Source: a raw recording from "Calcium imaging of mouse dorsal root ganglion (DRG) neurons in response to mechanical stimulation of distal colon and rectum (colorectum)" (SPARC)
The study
The authors record mouse dorsal root ganglion (DRG) neurons, ex vivo and still connected to the distal colon and rectum (colorectum), to characterize how colorectal afferents respond to mechanical and chemical stimuli and where they lie in thoracolumbar and lumbosacral DRGs.

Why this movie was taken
It is one of many recordings, collected ganglion by ganglion. This is the L5 DRG of mouse 20200529 (male, 25.8 weeks, zymosan group). VGLUT2 sensory neurons express the calcium sensor GCaMP6f (brighter when calcium rises); widefield. The stimulus, read from the file name, is probably graded colorectal distension (steps from 15 to 60 mmHg); onset times are not recorded. Only a small share of a ganglion's neurons serve the colon. Top panel: fluorescence, reduced in size. Bottom panel: the same field, aligned, showing each spot's rise over its baseline relative to its surroundings (black none, white 4%), lightly smoothed in space and time; it hides field-wide changes, and focus shifts, movement or debris can light it up. Rings or crescents there are probably dust. 175 frames, 0 to 34.8 s, one in 12 kept, so brief events can be missed. Scale not recorded. The recording was not chosen for its content and may be uneventful.

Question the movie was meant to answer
Do any neurons in this ganglion change their calcium signal during the recording, and if so, where and when?

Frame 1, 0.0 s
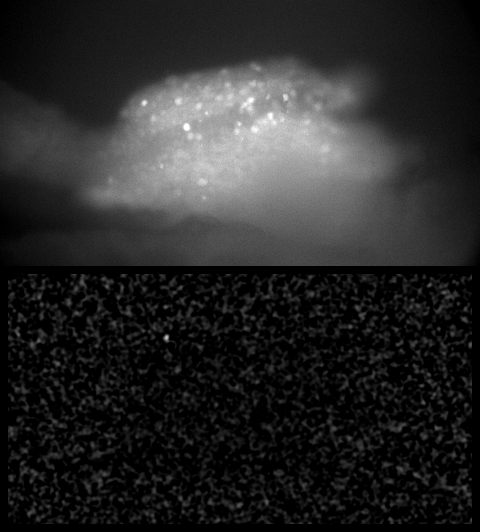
This is an L5 dorsal root ganglion, a cluster of sensory neuron cell bodies, each sending one axon branch to the periphery and another toward the spinal cord. In colorectal afferents, stretch of the gut wall opens mechanically gated channels in the peripheral endings. If the depolarization triggers spikes, these travel along the axon and can invade the soma, where voltage-gated calcium channels open and calcium binds GCaMP6f. A brightening soma therefore reports firing, though single spikes may go unseen. Graded distension, the probable stimulus, would separate low- from high-threshold afferents; zymosan, an inflammatory agent, can sensitize such afferents in other work. Few L5 neurons are expected to serve the colon, since L5 mostly supplies the hindlimb.

At the start, the ganglion appears largely quiet. Round somata stand out from the diffuse glow of out-of-focus tissue, and a few are very bright, but resting brightness may reflect sensor expression, high resting calcium or poor cell health rather than firing. These bright cells show no matching rise above baseline. The exception is one compact spot at the ganglion's upper margin, possibly a neuron already active or recovering from earlier activity; one frame cannot exclude movement at that edge. Its time course should help decide.

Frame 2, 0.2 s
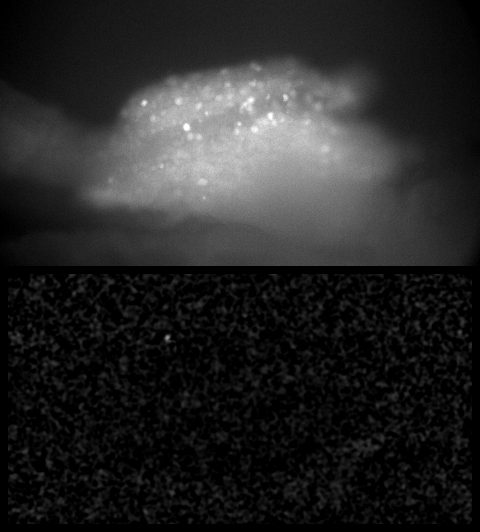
The ganglion stays quiet over this fifth of a second: no soma that was at baseline begins a calcium rise, and the brightest resting cells hold steady. That fits their brightness being a standing property, such as high sensor expression, rather than ongoing firing, although two frames are a short test.

The compact spot at the upper margin persists, slightly dimmer. A neuron pumping calcium back out after a burst could fade like this, since GCaMP6f signals in other neurons decay over tenths of a second to seconds. However, the drop is small, the map is smoothed in time, and the spot sits right at the tissue edge with no clearly brightening soma beneath it and a hint of a shift in position. A drifting particle or edge movement is therefore at least as likely. A faint haze over the blurred deeper tissue is too weak and diffuse to call a cell response.

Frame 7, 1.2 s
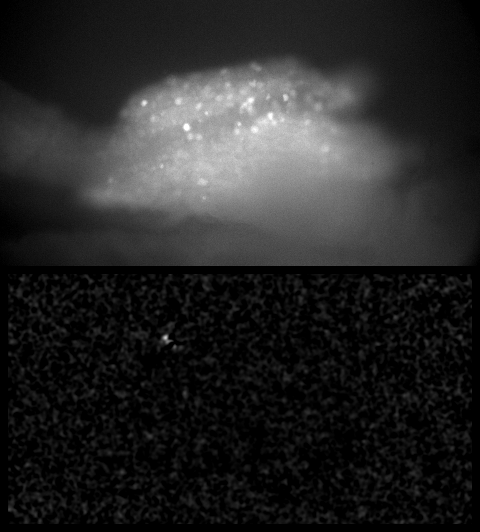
One neuron on the lower flank, on the side away from the blurred deep tissue, probably fires briefly. A compact, soma-sized spot beside a small bright soma appears by 0.6 s, peaks at 0.8 s at about 1% on the map and is fading at 1.2 s. The ganglion barely moves meanwhile, and the same spot also flashes in three other recordings of this ganglion, two of them with shear flow instead of distension, so a real cell is likelier than noise or movement. Spikes invading the soma would open its calcium channels and give this quick rise and slower fall. Without the stimulus time, spontaneous firing cannot be told from a response. The brightest resting cells show no rise, so their brightness is not changing activity.

The spot at the upper margin did not keep fading, so the recovery from a burst suggested earlier looks unlikely. It strengthens and spreads into irregular fragments around a dark gap, which suits a shifting tissue edge or particle better than one rounded soma.

The haze over the deep tissue narrows into a streak and is gone by 1.2 s, probably slight movement or focus change.

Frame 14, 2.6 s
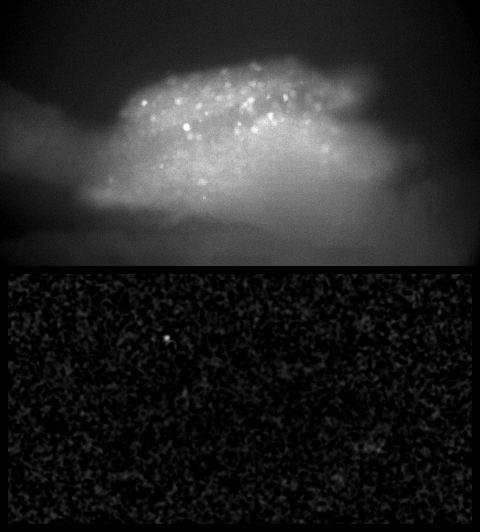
The flank neuron that probably fired near 0.8 s finishes clearing its calcium by about 1.4 to 1.6 s, and no soma starts a new rise by 2.6 s. In a similar preparation, somatic GCaMP6f returns to baseline within 1 to 2 s of firing (PMC6513768), so a single spike or short burst would fit. The brightest resting cells show no rise.

The spot at the upper margin stays in place, but its side fragments fade, leaving one small, rounded point by 2.6 s. That shape is more cell-like than before, so a small neuron with slowly changing calcium remains possible. Yet no soma visibly brightens there, and a signal lasting since the first frame shows no onset. A speck or edge, with its fragments changing as the tissue shifts slightly, still seems likelier.

Faint, ragged patches appear at 2.6 s over the deep, blurred tissue. They barely exceed the noise and lack a soma outline, so they probably reflect slight movement or focus change, like the earlier haze.

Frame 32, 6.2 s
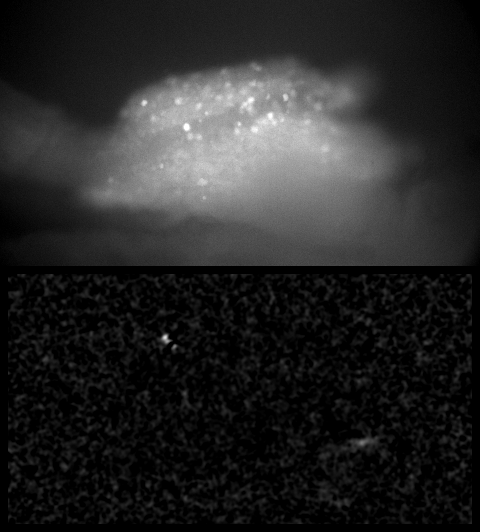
The ganglion's neurons show no clear calcium rise for these 3.6 s: the flank neuron stays at baseline and the brightest resting cells do not rise. If distension is under way, it has recruited no afferent detectable here in this interval.

The whole ganglion jerks at 5.4 s by about a tenth of a soma's diameter and blurs for that frame, then settles back within about half a second. The tissue is therefore being moved, although whether by the gut, the nerve or the bath is unknown. In the deep, blurred tissue the ragged patches reshape from moment to moment, spread toward the lower flank around 5 s, before the jerk, and gather into a short, brighter streak by 6.2 s. An active neuron should hold a fixed, rounded outline; a signal that shifts and stretches more probably reflects tissue slipping or changing focus. Light from active cells below focus would not readily explain the narrow streak.

The spot at the upper margin keeps its place, but its side fragment and dark gap return by 3.2 s and persist, so the cell-like shape at 2.6 s was only momentary. This again favours a speck or shifting edge over a neuron.

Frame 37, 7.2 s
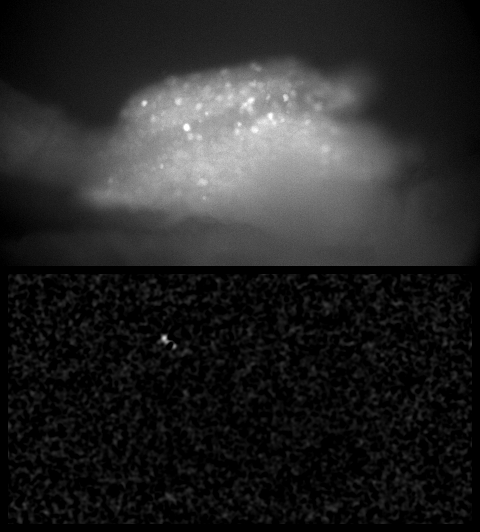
The ganglion shifts slightly again, by well under a tenth of a soma's diameter between 6.4 and 7.0 s, while its neurons show no convincing calcium rise. The flank neuron that fired near 0.8 s may flicker at 6.8 to 7.0 s, but this barely exceeds the noise.

The streak over the deep, blurred tissue weakens and rounds off by 6.4 s, is nearly lost at 6.6 s, returns faintly at about the same place by 6.8 to 7.0 s, and is gone at 7.2 s. This return could suggest repeated firing by a cell below focus. However, in a similar preparation somatic GCaMP6f takes 1 to 2 s to recover (PMC6513768), whereas the streak vanishes within 0.2 s, and an out-of-focus cell should give a broad glow. Because the changes come as the ganglion moves, tissue rocking past a fixed blemish or brightness gradient is more likely.

The spot at the upper margin persists with its fragment and dark gap. With neither a clear onset nor a decay, it still behaves more like a speck or edge than a neuron.

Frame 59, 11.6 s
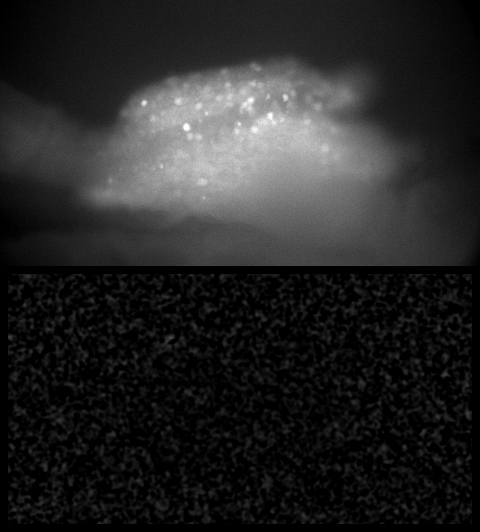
A neuron among the bright upper somata almost certainly fires, the clearest calcium response so far. A soma-sized round spot, over a dim part of the ganglion between the bright cells and the upper margin, jumps up at 8.2 s, to about 3.6% above its neighbours before smoothing, falls to about a third of that by 8.6 s and is gone by about 9 s. The ganglion holds still, so movement cannot explain it. In a similar preparation a single spike raises somatic GCaMP6f by more than 3% (PMC6513768), so one spike or a short burst would suffice. The same spot flashes in other recordings of this ganglion, including two with shear flow, so neither distension nor the colon need be the cause. The lower-flank neuron may rise weakly at 7.8 to 8.0 s.

The brightest resting cells do not rise, and the deep tissue stays near noise.

The long-lasting spot at the upper margin shrinks and dims from about 8 s, is faint by 9.4 s and nearly gone at 11.6 s. No soma visibly dims there, so slow drift of the tissue edge or a speck remains likelier than slow calcium clearance.

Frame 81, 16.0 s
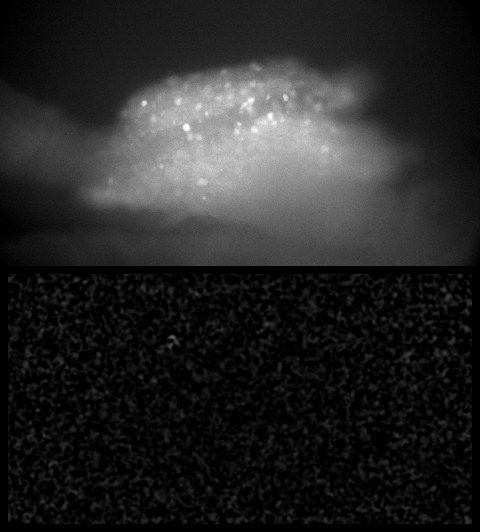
The neurons that fired earlier give no clear new response over these 4.4 s. The upper neuron that fired at 8.2 s stays at baseline, and the lower-flank neuron shows only a possible, near-noise rise at 15.4 to 15.6 s. The brightest resting cells do not rise.

The spot at the upper margin returns in its old place, compact by 12.4 s, then irregular, and by 16.0 s it is a small arch around a dark gap. Its return would suit a neuron firing again, but it comes as the whole ganglion shifts slightly at 11.6 s, and it weakens again as the ganglion moves back by 13.6 s. Calcium filling a soma should also keep a rounded outline, and none visibly brightens there. A speck or the tissue edge moving back and forth is therefore much likelier, and the earlier idea of one slow drift is too simple.

In the deep, blurred tissue, a faint patch at 13.0 s and a small spot at 13.6 to 13.8 s are gone by 14.6 s. They accompany the same backward shift, so movement explains them better than a neuronal response.

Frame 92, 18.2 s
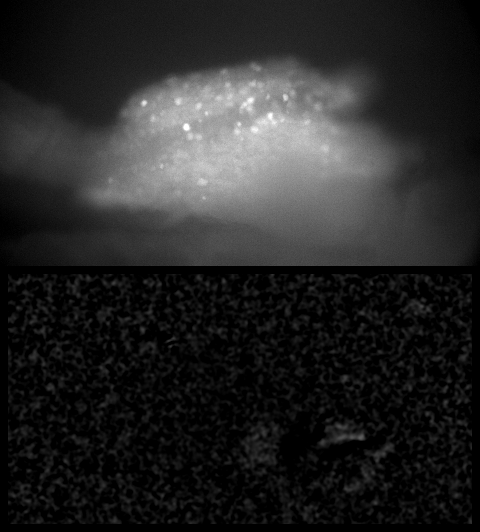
The ganglion's neurons give no clear response for another 2.2 s. The lower-flank neuron may rise weakly at 16.4 to 16.6 s, near the noise level. The brightest resting cells do not rise.

The abrupt change is in the deep, blurred tissue of the lower flank. It sits near the noise level through 17.8 s, but by 18.2 s it shows a slanted streak bordered by dark bands, with fainter patches on either side. A firing neuron could rise this fast, but it should brighten as a rounded soma or, below focus, a broad glow. Paired gain and loss instead suggests that tissue slipped or something drifted across it, and the patches may partly arise because the map compares each spot with its surroundings. The sharp somata shift at the same time, by only a few percent of their diameter, and one near the deep tissue blurs, so a slight movement or focus change involves more than the deep tissue. A distension-evoked tug is possible but untestable without stimulus times.

The spot at the upper margin keeps changing shape, from arch to fragments to point, and is a faint line by 18.2 s, which again favours a speck or shifting edge.

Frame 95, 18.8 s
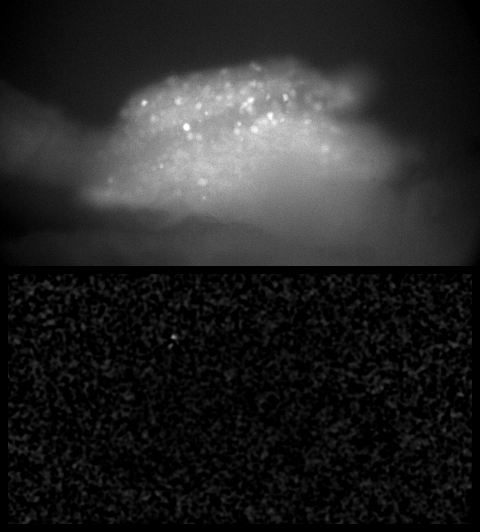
The ganglion's neurons show no convincing rise, and the disturbance in the deep, blurred tissue proves short-lived. The streak, its dark borders and the flanking patches hold through 18.4 s, weaken together by 18.6 s and are gone by 18.8 s. A GCaMP6f signal in one neuron could largely decay this fast after a single spike, but would not readily explain why gains and losses over such a wide area vanish together. Tissue slipping and springing back, or something passing across it, fits better, so the event is probably mechanical. Whether gut distension caused it remains unknown. A soma near the deep tissue also regains its sharpness by 18.8 s, which supports a brief focus change.

The lower-flank neuron is just above its usual level at 18.8 s, too weak to call alone.

The spot at the upper margin changes over the same interval, from a faint line to a compact point with a small fragment beside it. No soma visibly brightens there, so a speck or edge shifting with the ganglion remains likelier than firing.

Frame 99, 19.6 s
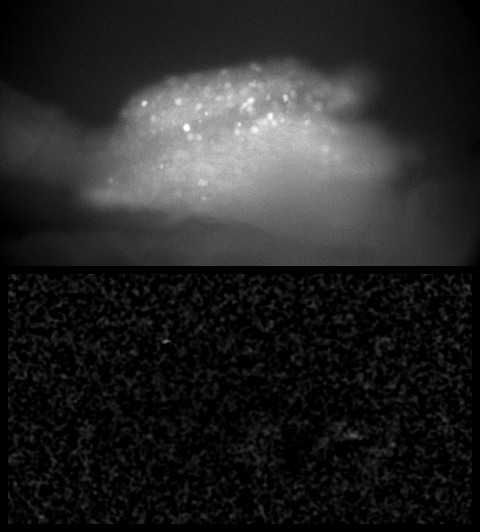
The lower-flank neuron fires again, probably as a brief burst. Its soma-sized spot, in the place that flashed near 0.8 s, rises at 19.0 s, peaks at 19.2 s at about 2% over its neighbours before smoothing, and is back near noise by 19.6 s. The ganglion holds still while it rises and peaks, so movement is unlikely, and its return to one fixed place supports a single active cell. No bright soma lies there, but a neuron with little sensor or slightly below focus would look dim at rest. The other somata show no rise.

The ganglion itself jerks between 19.4 and 19.6 s by less than a tenth of a soma's diameter. With that jerk the deep, blurred tissue is disturbed in weaker form: a faint slanted dark band at 19.4 s, then at 19.6 s a small patch directly against a dark strip, with haze around it. Paired gain and loss with visible displacement again suits movement.

The upper-margin spot stays compact until 19.2 s, breaks up at 19.4 s and is a short line by 19.6 s, much as at 18.2 s. Shared movement explains this better than a firing cell.

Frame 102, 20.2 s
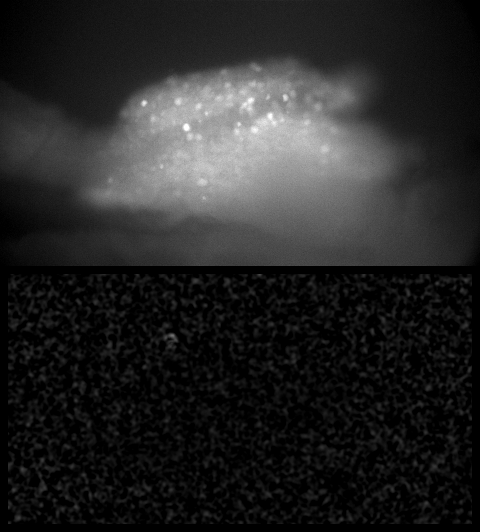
The ganglion's neurons show no new rise as the second deep-tissue disturbance dies away, and the lower-flank neuron stays near baseline after its burst at 19.2 s. The patch and its dark strip weaken by 19.8 s, persist as a faint slanted streak at 20.0 s and are gone by 20.2 s, so this weaker event, like the one at 18.2 s, lasted well under a second. A brief burst in one neuron could be that short, but a signal that stretches and shifts as it fades better suits tissue settling back into place. Several somata near the deep tissue look slightly crisper at 20.2 s than at 19.6 s with no local calcium rise, which fits a small focus change.

At the upper margin, the short line becomes a compact point by 20.0 s and an arch around a dark gap by 20.2 s, much as at 16.0 s. Returning to an earlier shape suggests a fixed speck or edge moving back and forth, rather than a soma filling with calcium.

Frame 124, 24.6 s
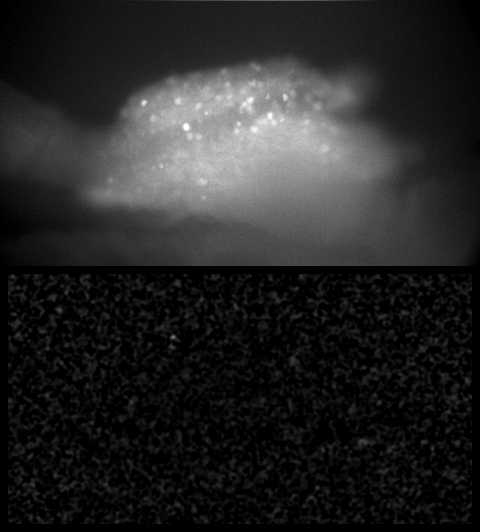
The ganglion's active neurons give no clear new transient for 4.4 s. The upper neuron stays at baseline and the lower-flank neuron shows at most a near-noise flicker at 21.4 s. Beside one of the bright upper somata, a different spot has crept up to roughly 0.5% on the map and is just visible as a faint patch at 24.6 s. The other two cells gave transients lasting about a second or less, so this slow creep would have to be slowly accumulating calcium, but the ganglion is also drifting slightly sideways, and a bright cell's edge could produce it.

The deep, blurred tissue is disturbed again: a slanted dark band with faint haze beside it appears at 21.6 s and is gone by 22.4 s, and a weaker dark area with a small patch beside it forms at 24.6 s. Repeated pairing of loss and gain again favours movement over firing. At 24.6 s the whole ganglion shifts slightly and somata near the deep tissue look blurrier than at 20.2 s, which fits a small movement and focus change.

The upper-margin spot becomes a short line at 21.6 s, as in both earlier disturbances. It is more point-like at 24.6 s, so the link to movement is imperfect.

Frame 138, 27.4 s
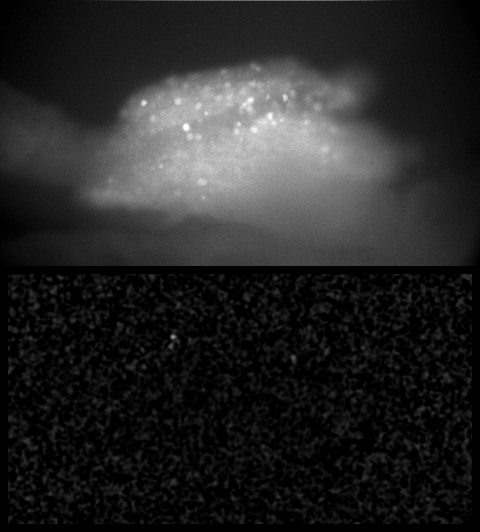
The spot beside one of the bright upper somata, about where a dimmer soma lies, strengthens to about 1%, but movement explains the step at least as well as calcium. It becomes compact by 26.4 s, peaks near 26.8 s and is still there at 27.4 s. Sustained low-rate firing could raise the calcium of one soma this way. However, the spot jumps just as the whole ganglion steps sideways at 26.2 s, by about a twentieth of a soma's diameter, and the ganglion stays displaced, so a persisting spot is no evidence against a mechanical cause. The bright neighbour's edge could then produce it. No soma visibly brightens, and the same place stays quiet in other recordings of this ganglion, unlike the two neurons that gave brief transients earlier.

The deep, blurred tissue is disturbed at 26.0 to 26.4 s, with the same step, and settles by 27.0 s. The upper-margin spot strengthens by 27.0 s, again consistent with movement. The other somata show no rise.

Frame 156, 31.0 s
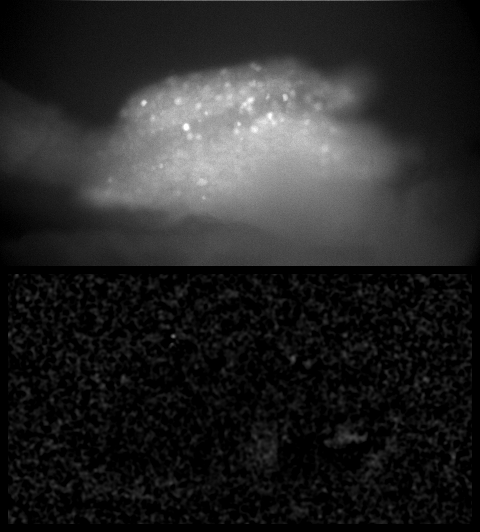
The lower-flank neuron fires again, probably as a longer burst. Its spot rises from about 30.0 s, reaches just over 1% on the map at 30.6 s and is falling by 30.8 to 31.0 s. The ganglion holds still from 30.2 s until the spot is falling, and the place is the one that flashed near 0.8 and 19.2 s, so this cell appears to fire occasionally through the recording. A slower rise than before could mean several spikes summing. A step of distension could drive it, but the earlier firing and the absence of stimulus times leave spontaneous activity as likely.

The candidate spot beside the bright upper soma weakens, stays visible at about 0.6% through 28.6 s, recovers by 29.4 s and remains at 31.0 s. It keeps company with the ganglion's sideways displacement, so slow movement of its neighbour's edge is still as good an explanation as sustained calcium. The upper-margin spot is strong through most of this interval and faint at 31.0 s.

The deep, blurred tissue is disturbed again at 31.0 s, as the ganglion begins to step back sideways: a ragged streak and broad patches flank a dark area, as at 18.2 s, which suits movement. The other resolved somata show no rise.

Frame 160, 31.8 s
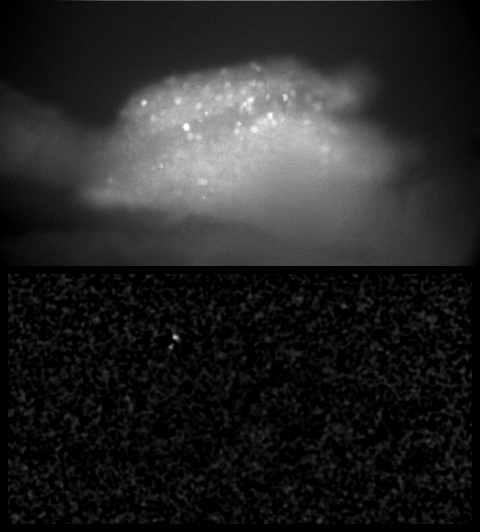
The candidate spot near the bright upper somata shrinks as the ganglion steps back sideways, which weakens the case for a calcium response. It is still present at 31.2 s, fainter at 31.4 s and near noise level by 31.6 to 31.8 s, while the displacement present since about 26 s is mostly undone. Calcium clearing after low-rate firing could look like this, but the step up and the step down both accompany movement. The upper-margin spot does the reverse, nearly vanishing at 31.2 s and returning strongly by 31.6 s with its fragment and dark gap, as different edges could under one small shift. A weakly active neuron is not excluded.

The deep-tissue disturbance peaks around 31.2 s, when the ganglion's somata also blur, as patches flanking a dark area, then largely fades by 31.8 s, again like tissue slipping and returning. The lower-flank neuron is back at baseline and the other resolved somata show no rise.

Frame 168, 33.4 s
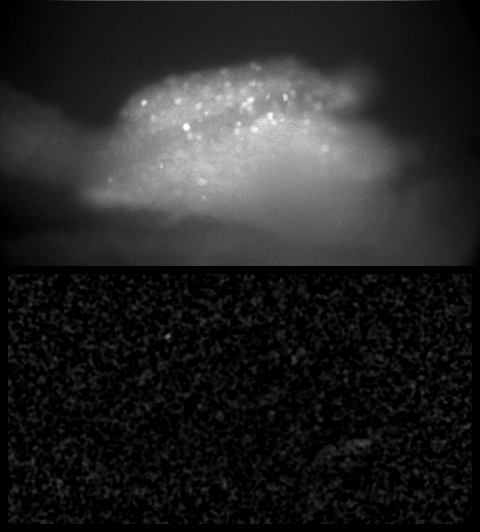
The candidate spot near the bright upper somata partly returns, this time without a matching sideways shift, so its cause stays open. It is weak at 32.0 to 32.4 s, clearer in the same place from 32.6 s and no stronger by 33.4 s, at under 1%. Slightly raised calcium from low-rate firing could do this, and the fixed position allows for it, but a bright neighbour's edge responding to a small focus change would look similar. The upper-margin spot, strong at 32.0 s, roughly halves by 32.6 s and partly recovers as a small point by 33.4 s. One gains while the other loses at first, as at 31.6 s, but the match is too loose to prove shared movement.

Neither neuron that gave brief transients earlier, the upper one or the lower-flank one, clearly fires again here. The deep, blurred tissue forms another slanted streak from 33.2 s, drawn out rather than soma-shaped, again suiting movement. It becomes clear only after the candidate returns, so it does not explain that return. The other resolved somata show no rise.

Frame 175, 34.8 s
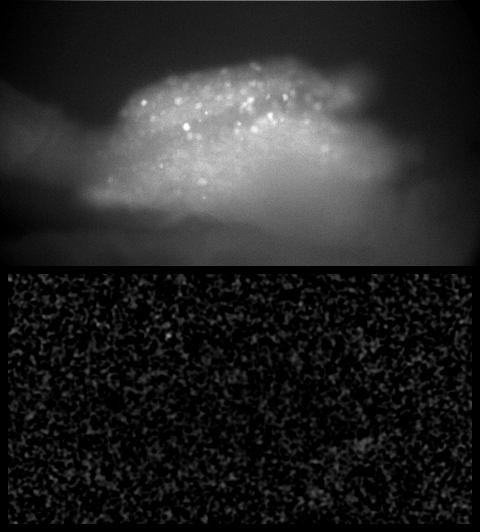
The ganglion ends the recording with its two active neurons quiet. The upper neuron had fired once, near 8.2 s, and the lower-flank neuron probably fired near 0.8, 19.2 and 30.4 s. The candidate beside the bright upper soma weakens by about 34.0 s, shows again in the same place at 34.6 s and is not distinct at 34.8 s, when the map is also noisier. The upper-margin spot is strong at 34.6 s too, so their opposite swings are not consistent. Slow calcium elevation in that cell stays possible but unproven.

The upper-margin spot strengthens from 33.6 s, with its familiar fragment and dark gap, then shrinks to a point, again more like a shifting speck or edge than a soma. The deep-tissue streak outlasts most earlier disturbances but stays ragged, which still favours movement.

If distension was delivered, no firing here can be tied to it. Few responders would be expected: in a similar preparation only 7 of 791 colorectal afferents lay in L5, all high-threshold (PMC6513768). The two active neurons may well serve other targets and fire spontaneously, and brief, weak or out-of-focus firing could have been missed.

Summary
In this ganglion, spikes invading a sensory soma admit calcium and brighten GCaMP6f. Two neurons probably did this, each in a soma-sized spot that stayed in place. One, among the bright upper somata, jumped by about 3.6% over its neighbours at 8.2 s and was clear by about 9 s. The other, on the lower flank away from the deep tissue, rose by 1 to 2% near 0.8, 19.2 and 30.4 s. The brightest resting somata showed no rise, so their brightness is not changing activity, although several reach the ceiling of the displayed fluorescence and only the map of change tests them.

Other changes look mechanical. The ganglion jerked or stepped by up to a tenth of a soma's diameter, notably at 5.4, 19.6, 26.2 and 31.0 to 31.2 s. In the deep, blurred tissue, streaks paired with dark bands came and went, notably at 18.2, 19.6, 26.0 to 26.4 and 31.0 to 31.2 s. A signal at the upper margin, just outside the ganglion's outline, changed shape and moved by about its own width, as a speck or edge would and a soma should not.

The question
Yes, probably two neurons changed. The upper one is nearly certain: a sharp rise and smooth decay without movement, at a place that also flashes in other recordings of this ganglion. The lower-flank one is weaker, but repeats here and in three other recordings. Weaker rises in it near 7.0, 8.0, 15.6 and 16.6 s are close to noise.

A third site, beside a bright upper soma, is doubtful. It crept up from about 16 s, peaked near 1% at 26.8 s and stayed unsteadily raised until the end. It largely followed the ganglion's sideways drift and has no counterpart in the other recordings.

No firing can be tied to distension, because stimulus times are missing and both active neurons also fired in recordings with shear flow. In a similar preparation only 7 of 791 colorectal afferents lay in L5, all high-threshold (PMC6513768), so these cells may serve other targets. Brief, out-of-focus or field-wide responses could be missed, and steady firing would be absorbed into the baseline.

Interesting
1. The upper neuron's transient lasted under a second. In a similar preparation one spike raises somatic GCaMP6f by more than 3%, and the signal recovers in 1 to 2 s (PMC6513768), so a single spike or short burst is likely. The full-rate recording would show how many rises it contains.

2. Both neurons fire occasionally under two different stimuli. That suggests spontaneous activity, perhaps from cut axons or zymosan inflammation, but colonic drive is not excluded. Their traces could be aligned with logged colon pressure and flow, compared with unstimulated and saline-group ganglia, and repeated with the colonic nerve blocked by tetrodotoxin.

3. The ganglion moves repeatedly, and the slow candidate moves with it. Movement is well supported, but its source is unknown: distension tugging the attached nerve, colon contraction or bath flow. Logging pressure with displacement, slackening the nerve or stopping the flow would separate these. Nifedipine, which relaxes the colon, was already in the bath in a similar preparation (PMC6513768), so if it was used here, contraction is less likely.

